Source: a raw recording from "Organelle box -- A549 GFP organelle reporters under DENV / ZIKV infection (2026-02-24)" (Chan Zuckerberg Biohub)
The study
Live A549 human lung adenocarcinoma cells, each well carrying one GFP-tagged organelle marker (MAP4, TOMM70, VPS35, ATG101, RAB11A or PEX3), were imaged in 3D every 6 hours on a spinning-disk confocal. There were four conditions: two uninfected replicate wells, one with Dengue virus and one with Zika virus.

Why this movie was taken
It is one field of uninfected control well A1, for comparison with infected wells. The left panel shows GFP-tagged MAP4, a marker for microtubules; the right shows label-free phase of the same field, one plane, reconstructed from brightfield. There are 4 frames, at 0, 6, 12 and 18 h after the first; scale 0.352 µm per pixel. Filming began a few hours after virus was added to the infected wells; no dose is given. GFP is a maximum projection that may miss part of the cells' depth, shown reduced in size with gamma 0.7 and fixed contrast; the brightest parts can saturate. Bleaching, drift and focus are uncorrected. Cells can move, divide or detach unseen between frames. Fields of one well may overlap and are not independent replicates. The machine-predicted nucleus and membrane channels are not shown.

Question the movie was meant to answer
Without virus, how do the MAP4 signal, cell shape and cell number look over 18 h, and do they change?

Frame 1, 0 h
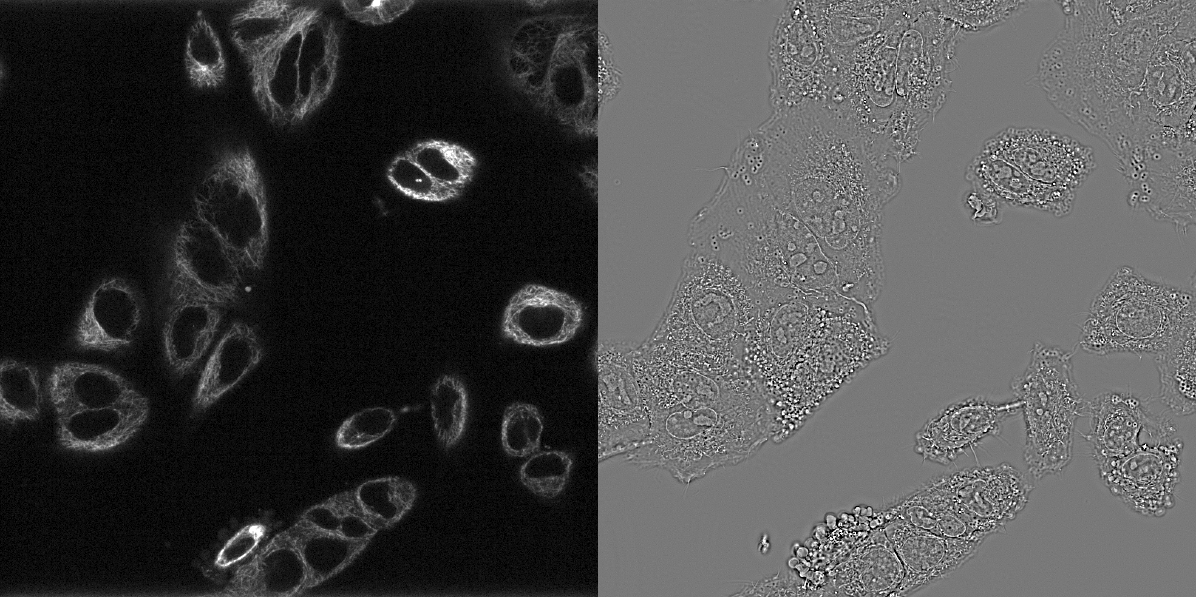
These A549 lung epithelial-type tumour cells are mostly in interphase, attached and spread in islands that cover about half the field, with open substrate around them. MAP4 binds along microtubules and helps stabilise them; this network supports cell shape, carries organelles and vesicles, and is rebuilt into a spindle at mitosis. Here MAP4-GFP forms fine filaments that wrap around the nuclei, leaving them dark, but the visible network stops well short of many cell edges: in phase, the broad cells have wide, thin margins with almost no MAP4 signal. Cells that look separate by MAP4 are therefore often touching neighbours. Broad, flat cells show a dim, open mesh, whereas compact cells such as the bright pair are more intense, through greater thickness, higher expression or denser bundling.

In that pair, a MAP4-rich strip separates two nuclei and matches a boundary in phase, so they are probably two closely apposed cells, perhaps recent sisters. Two dots over one nucleus could be centrosomes, though the projection cannot prove it. A thin, MAP4-containing process joins two cells lower in the field, either a protrusion or a late division bridge. No clear spindle is visible. One small cell carries MAP4 as an intense closed rim, about 24 µm long, beside a cluster of large blebs, suggesting stress or death even without virus.

Flaviviruses such as Zika reorganise host microtubules (PMC8699624), so this well tests how much change occurs unprovoked. A549 cells typically double in about a day, but six-hour gaps will miss most mitoses.

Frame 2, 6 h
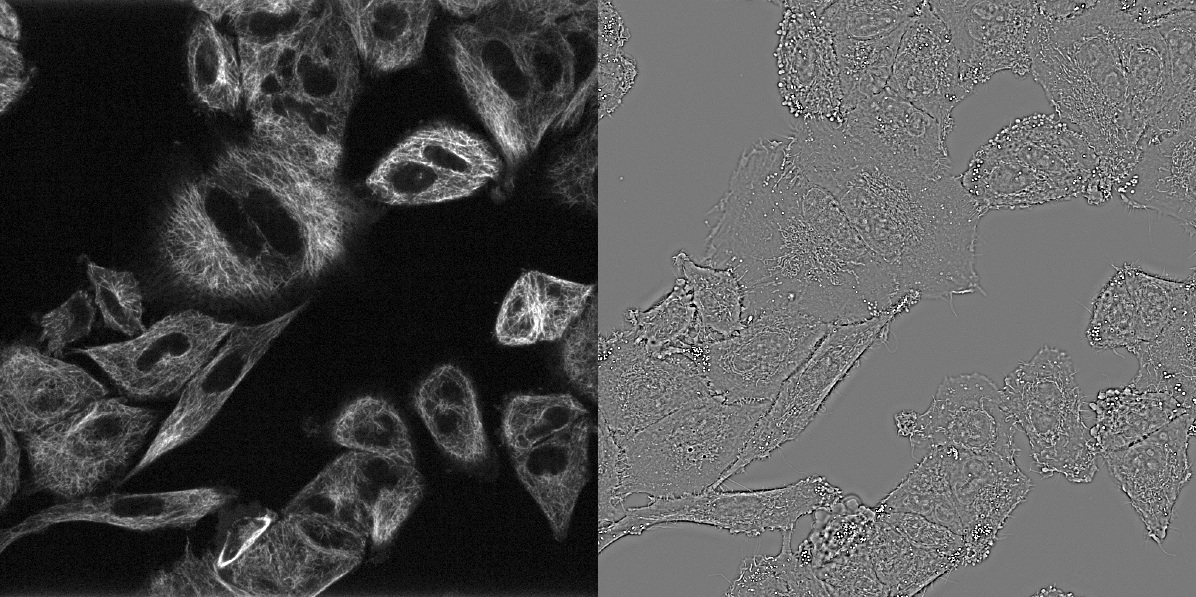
The uninfected cells have spread and moved, covering about 68% of the field against 53% before, so in phase most islands now touch. The large flat cells at the centre extend a thin, MAP4-poor lamella that reaches the bright pair, while dense microtubules fan out from around their nuclei. Tapered cells nearby carry microtubules along their long axis, as expected of polarised, migrating cells. The bridge-like process between the two lower cells is gone, so it was retracted or severed.

A compact, strongly labelled cell with one nucleus has probably divided: in its place lie two nuclei in similarly labelled halves that meet at a thick MAP4 bundle, both brighter than the neighbour beside them. The division itself fell between frames.

The bright pair has enlarged. A MAP4 strip still lies between its nuclei, but the boundary is no longer clear in phase, so two cells or one binucleate cell both remain possible.

MAP4 looks stronger and more filamentous almost everywhere, and it fills about 69% of the area cells cover, up from 37%. Flattening could contribute, but so large a jump more likely reflects a focal shift toward the cell base, so this need not mean more MAP4. No spindle is visible, and other births cannot be separated from arrivals. The stressed cell keeps its MAP4 rim, now more angular and thickest along one side, and is probably still deteriorating.

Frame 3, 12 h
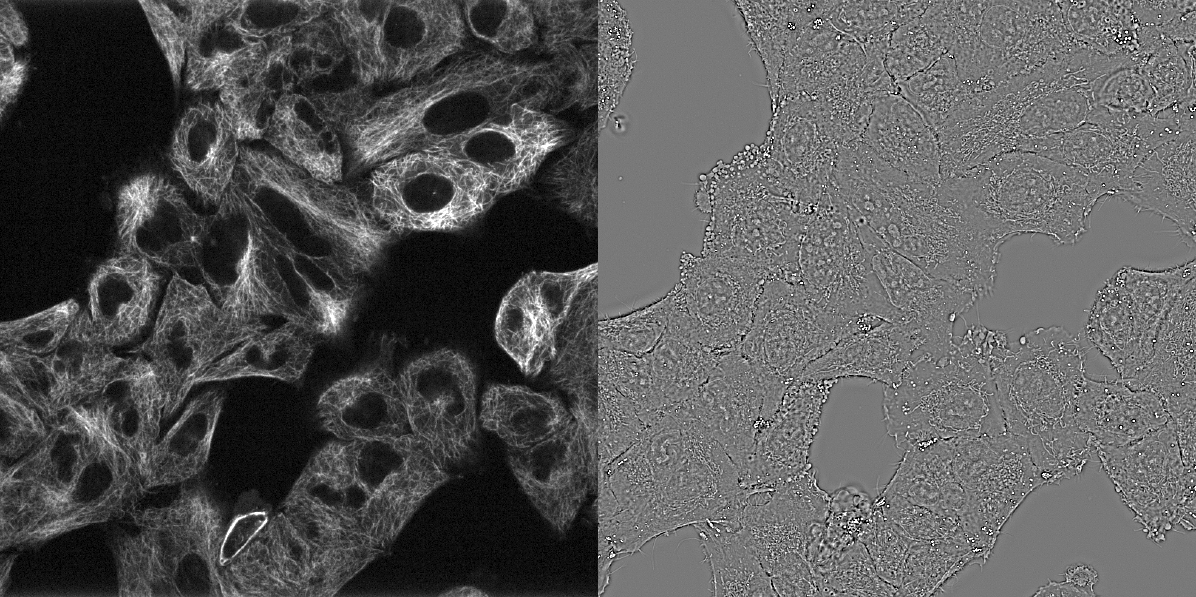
The uninfected A549 cells keep migrating and spreading, filling the spaces between the joined islands until they cover about 78% of the field. A small enclosed gap, roughly 700 µm², remains between the left and lower groups, and wider open areas persist toward the sides. Cells bordering the small gap form smooth, concave edges with microtubules running along them, probably because actin tension shapes the margin and microtubules align with it.

The broad central territory, with two nuclei in one microtubule ring at 6 h, now holds several large nuclei separated by bundles that converge on MAP4-rich foci. Division is plausible, but neighbours may have moved in. A bright spot between two nuclei could be a centrosome or a late division remnant. More nuclei are visible overall, yet no clear spindle is seen.

The two nuclei of the bright pair have moved apart, from about 14 to 27 µm between centres, each within its own network, so two cells again seem likelier than one binucleate cell. The probable daughters from 6 h stay side by side.

Interphase networks remain filamentous, with no general MAP4 loss or collapse. The stressed cell persists as a bright, angular rim beside granular material, probably dead.

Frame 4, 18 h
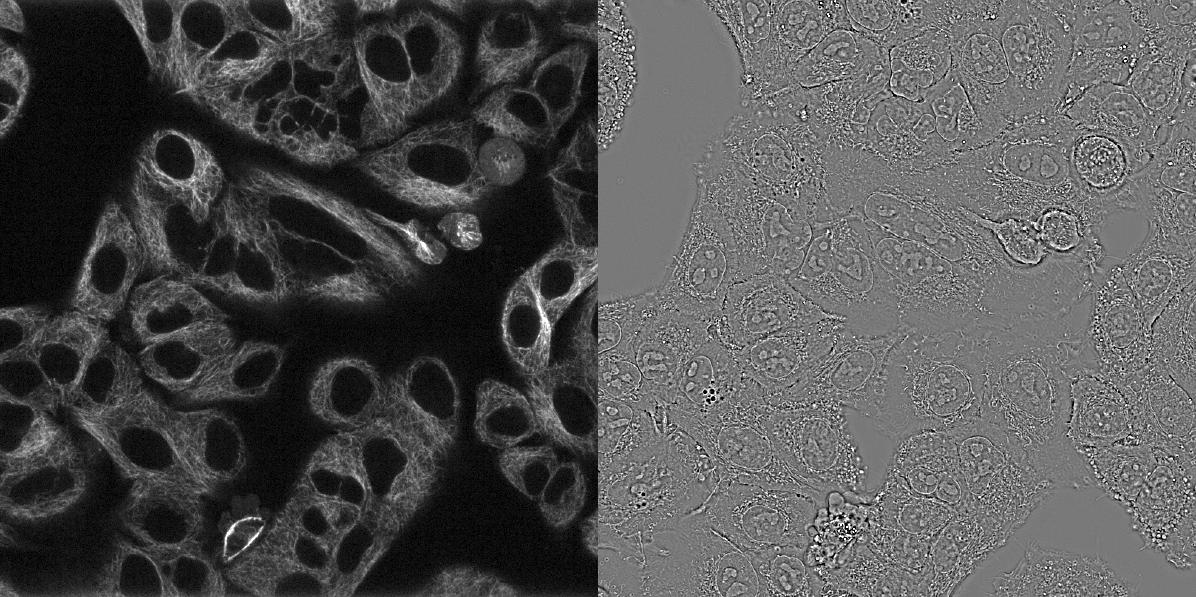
The uninfected cells are still proliferating, and this is the first clear spindle. One cell has rounded up in phase, and its MAP4 is mostly diffuse around short, spindle-like filaments. In other cells, phosphorylated MAP4 detaches from microtubules (PMC6743305); if this happens at mitosis here, it would explain the haze. Nearby, two small, adjoining rounded cells are probably daughters in late division, one with a microtubule-rich tail; detaching, stressed cells remain possible. The bright pair is gone. The spread cell now lying there has a nucleus as large as that of the pair's big neighbour at 12 h, about 250 µm² against 130 to 150 µm² in the pair, so it is probably that neighbour. The rounded cells may then be the pair and its progeny, but the six-hour gap hides this.

Phase shows flat lamellae spreading over much of the open central substrate and narrowing the lower gap from about 730 to 170 µm²; cells now cover about 87% of the field. MAP4 barely labels these lamellae, and its share of the cell-covered area falls from about 81 to 60%, so a higher focal range probably misses basal microtubules. One upper cell region has several dark compartments separated by MAP4 strands. In phase many have nucleus-like outlines with nucleolus-like bodies inside, favouring lobed or multiple nuclei, in one cell or several crowded ones, over vacuoles.

Most networks remain filamentous, so without virus, spreading and division continue without general collapse. The bright rim persists beside its debris, consistent with a dead cell.

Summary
A549 cells use actin-driven protrusion to spread. Their microtubules, here reported by MAP4-GFP, support cell shape and transport, and are rebuilt into a spindle at division. At 0 h, the cells formed islands covering about half the field, with fine filaments around the nuclei and wide margins lacking visible MAP4. By 6 h, they had spread until most islands touched, and some had become tapered, with microtubules along their long axes; one compact cell had probably divided into two. By 12 h, the sheet had closed further, leaving a small enclosed gap with smooth, concave edges and wider openings to the sides. By 18 h, lamellae had narrowed that gap, and one rounded cell carried diffuse MAP4 around short, spindle-like filaments, the clearest evidence of mitosis. Two adjoining rounded cells nearby were probably daughters in late division, though stressed, detaching cells remain possible. The strongly labelled pair moved its two nuclei apart by 12 h and was gone at 18 h, when these rounded cells lay in its place. One blebbing cell carried a MAP4-rich rim from 0 to 18 h and was probably dead or dying.

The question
The movie answers this partly. Without virus, most cells keep a filamentous MAP4 network in all four frames, with no general collapse. Cells spread and migrate: they cover about 53, 68, 78 and 87% of the field at 0, 6, 12 and 18 h, and three other control fields also fill in steadily. Visible nuclei roughly double, from about 27 to about 55 by eye. Division contributes, as the probable daughters at 6 h and the spindle at 18 h suggest, but migration into the field cannot be separated from births, and some cells are multinucleate or overlap. MAP4 signal per cell-covered area is about twice its 0 h level at 6 and 12 h, then falls to about 1.5 times at 18 h. The other control fields show no such peak, so a focal shift is the likeliest cause, with flattening contributing, rather than more protein. A few fields still cannot establish variation among control wells.

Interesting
1. The dying cell's MAP4 rim lasts from 0 to 18 h, with the blebs outside it. In other cells, the execution phase of apoptosis builds a microtubule network that maintains the plasma membrane (PMC5713361); this could be one, or merely collapsed protein. Confidence is low. Tubulin, active-caspase and membrane-permeability staining would distinguish them.

2. Some cell regions contain several dark compartments separated by MAP4 strands, visible from 6 h and clearest in an upper region at 18 h, where phase shows nucleus-like outlines around many of them. Failed cytokinesis or mis-segregation could produce several or lobed nuclei, though crowded, overlapping cells remain possible and vacuoles less likely. Confidence is moderate that many compartments are nuclear, low on their cause. DNA, lamin and membrane staining, with imaging every few minutes, would test this.

3. Wide lamellae contain little visible MAP4, most strikingly at 0 and 18 h, when MAP4 fills only about 37 and 60% of the area cells cover, against 69 and 81% at 6 and 12 h. Thin basal microtubules may lie out of focus at 0 and 18 h, or actin may advance the edge before MAP4-bound microtubules enter. Confidence is moderate that focus explains much of it. Actin and tubulin imaging with basal z-sections would separate these.

